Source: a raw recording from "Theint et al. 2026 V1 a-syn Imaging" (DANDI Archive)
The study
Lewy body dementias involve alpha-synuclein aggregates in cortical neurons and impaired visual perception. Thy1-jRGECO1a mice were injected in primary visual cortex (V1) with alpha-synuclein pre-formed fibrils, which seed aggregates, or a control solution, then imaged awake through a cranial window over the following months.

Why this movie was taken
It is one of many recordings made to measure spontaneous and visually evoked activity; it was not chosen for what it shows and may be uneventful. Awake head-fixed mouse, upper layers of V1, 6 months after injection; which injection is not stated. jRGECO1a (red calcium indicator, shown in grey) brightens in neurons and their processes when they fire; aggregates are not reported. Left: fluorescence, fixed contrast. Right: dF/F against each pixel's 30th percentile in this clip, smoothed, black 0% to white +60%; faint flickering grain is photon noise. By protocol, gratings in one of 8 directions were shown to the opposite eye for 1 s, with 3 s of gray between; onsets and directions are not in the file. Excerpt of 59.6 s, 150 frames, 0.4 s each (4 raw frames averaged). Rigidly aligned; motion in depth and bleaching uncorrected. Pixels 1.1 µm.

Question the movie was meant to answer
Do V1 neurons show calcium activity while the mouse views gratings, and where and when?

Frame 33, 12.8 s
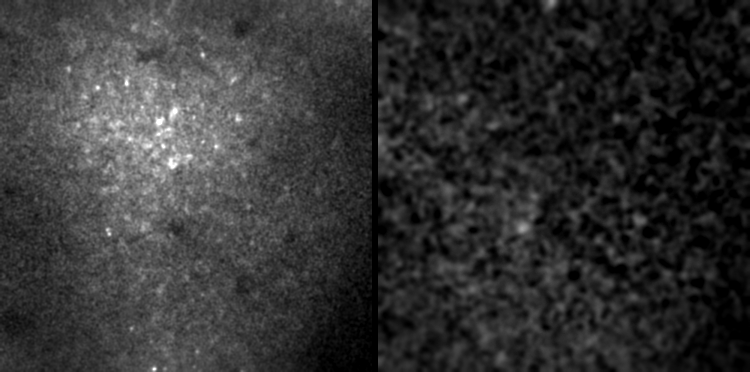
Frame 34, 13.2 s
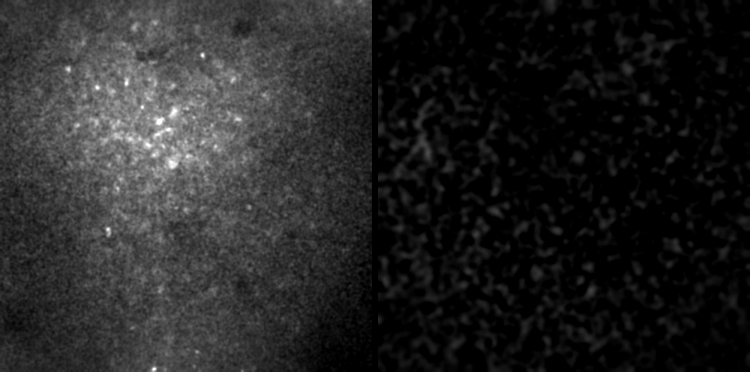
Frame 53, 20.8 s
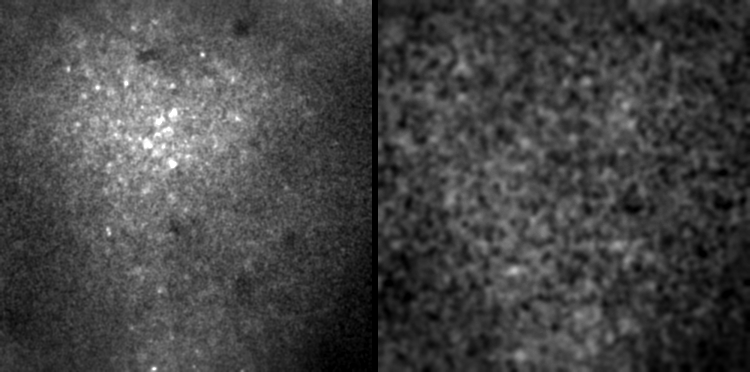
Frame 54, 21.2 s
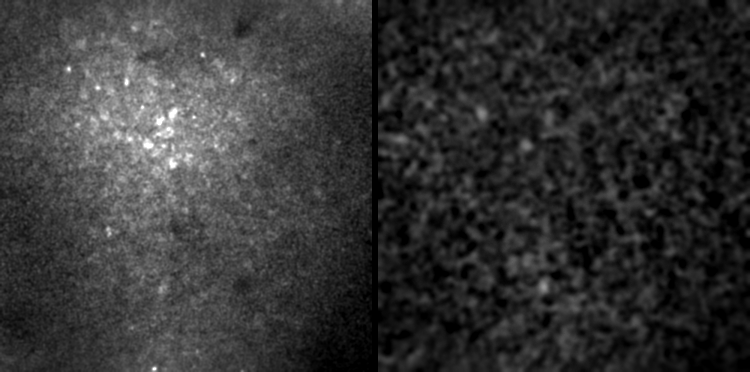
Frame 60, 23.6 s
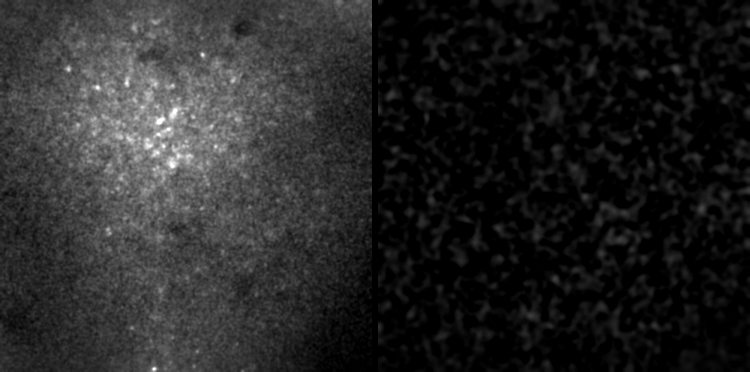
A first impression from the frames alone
One neuron fires repeatedly on an exact 4 s grid, skipping trials. By the notes, this body starts to fire at 10.8, 18.8, 30.8 and 42.8 s; the last event is still visible at 43.2 s in the sheets, in quiet neuropil. The intervals are 8, 12 and 12 s, all whole multiples of the 4 s grating interval, so all four onsets share one phase to within a frame. The notes recorded the recurrences but not this spacing. For one pre-chosen cell, three later onsets landing in the same tenth of the cycle would be about 1 in 1000 by chance; it was picked after the fact from about 20 recurring cells, so the true odds are much weaker. Four responses in about 15 trials is roughly what an orientation-tuned neuron would give if both drift directions of one axis drove it (2 of 8). That is inference. The first events come in the half of the clip where the field-wide 4 s pattern is unclear, so this cell may report the stimulus better than the neuropil does. It also fires in quiet neuropil at 43.2 s, which argues against contamination.

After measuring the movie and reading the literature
One visual neuron answers gratings, skipping most trials
One neuron in a mouse's visual cortex lit up four times in a minute, each time at the same point of the 4-second grating cycle, as an ordinary visual neuron that answers only some gratings would, but the stimulus times are not recorded.

What could settle this is missing: grating onsets, directions, and the rest of the 150 s recording. Within the clip, the first reader's timing is right. A V1 neuron left of the bright cluster rises at 10.8, 18.8, 30.8 and 42.8 s by 19-41% after neuropil subtraction, with a soma-sized body in each difference image. The largest event is clipped by the display, so its size is a lower bound. The last occurs while the field dims.

All 4 of 4 clear onsets fall in one 0.4 s bin of the 4 s cycle. Random onsets do this with p=0.001, so roughly 0.002-0.02 after allowing for how the cell was chosen; a block shuffle over all 35 bodies gave 0 of 1000. A faint fifth rise comes one bin late. Averaging could hide jitter within 0.4 s but could not make the rhythm; the short excerpt limits it to four events.

Elsewhere in the dataset, locking to 4 s is common and specific: 25 of 134 bodies with enough events, in 4 of 5 movies, against none at six control periods. Of these, 20 of 25 begin near the start of the cycle counted from the start of recording. This neuron begins at about 0.7 s; only 11 of 25 lie within 0.4 s of that, and those of the same mouse a month earlier begin about half a second sooner. In its own field, 5 of 55 other events share its bin, which is chance, and the 7-month movie has no locked cell. Grating drive is thus the best inference, about 85%, not a demonstration.

Why trials are skipped is less certain. In mouse 123 at 5 months, mouse 408 and weakly mouse 600, population patterns recur every 8 trials, suggesting a fixed direction order. Three movies, including this one, do not show it. If it applied here, the four responses would span three directions, against the proposed 'two directions of one axis'. Only 1 of 2 testable repeats was answered, and random trials would give a repeat 38% of the time. Tuning is therefore plausible, about 55%; unreliability or behavioural state remains a serious rival.

Tuned single-trial responses to eight grating directions are published for this mouse line (PMC6181368), so no new biology is left. The source paper could not be opened. Nothing here bears on alpha-synuclein: the injection is unstated and the neuron could not be followed to other months.

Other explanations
1. Both directions of one axis (2 of 8), as first read: about 15%. If order repeats every 8 trials, the 4 responses fall in 3 classes, too many for two directions; the cycle is not shown in this movie.
2. Untuned but unreliable, or gated by arousal: about 30%. 4 of 15 trials fits; behaviour is not available.
3. Spontaneous firing that fell on the grid by chance: about 12%. p 0.002-0.02 after selection, only four events, and no other main-movie cell reinforces that bin.
4. Locked to grating offset or another point in the cycle: not separable, since the onset is unknown; some locked cells elsewhere start at 2.7-3.1 s.
5. Neuropil or field-wide brightening: under 3%. A local soma remains after subtraction, and at 43.2 s the field is dim; but the field does brighten at 30.8 s.
6. Motion in depth: under 3%. Soma-only rise with decay; axial motion was not measured directly.
Projection, averaging, excerpt: the left panel has no projection or baseline division, and the spacing was measured there. Averaging 4 raw frames could hide up to 0.4 s of jitter but cannot make a 4 s rhythm in one soma: control periods are empty. The 59.6 s excerpt of 150 s limits the count to four and could flatter the regularity.
Rivals 1 and 2 are versions of a grating-driven cell.

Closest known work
Nearest: PMC6181368 (passages opened). Thy1-jRGECO1a mice, V1 layer 2/3, two-photon, gratings in 8 directions; subsets of cells give tuned responses, single trials are plotted (Fig. 3b caption), 52% of cells responsive. Same indicator, area and kind of stimulus; differs in light anaesthesia, no synuclein or control injection, known stimulus times. Nothing of biological interest is left as new.
PMC7092962 (passages opened): about half of superficial layer 2/3 V1 cells respond to gratings, mean preferred response 15.5% dF/F; ours are single-trial peaks of 19-41%, not directly comparable.
PMC6448874 (passages opened): tuned V1 cells to 8 directions, random order, fentanyl-based anaesthesia.
PMC8643497 (passages opened): fibril-seeded cortex imaged in S1, whisking-related, not visual.

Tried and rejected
Finding the cell at 5 and 7 mpi: image correlation with rotation peaked at 0.08 and 0.10, against 0.08 for an unrelated mouse.
8-trial cycle in the main population: not significant. Same for lag 3 at the main window (z 0.3); main-movie lag 2 was z -2.6, and lag 3 reached z 2.4 (p 0.0095) in a window 1.2 s later. Many lags and windows were tried, without correction.
The 8-trial effect in 123 5 mpi and 408 persists 1.2 s later (z 4.0, 2.5) and is gone at 2.0 and 2.8 s later.
The cell's own best lag of 32 s (r 0.65) is dropped as evidence: it is made by the two strongest events.
A pattern of one 8-trial repeat plus two 3-trial steps has p 0.018 for random trials, but was noticed afterwards.
Bumps at 46.8, 50.8 and 54.8 s as extra responses: no soma of this cell in difference images; at 50.8 s the neighbour brightens. The neighbour at (130,141) also rises off the grid at 25.6 s (z 3.2).
Other main ROIs with 3 or more events: several scatter over the cycle, R 0.13-0.87.

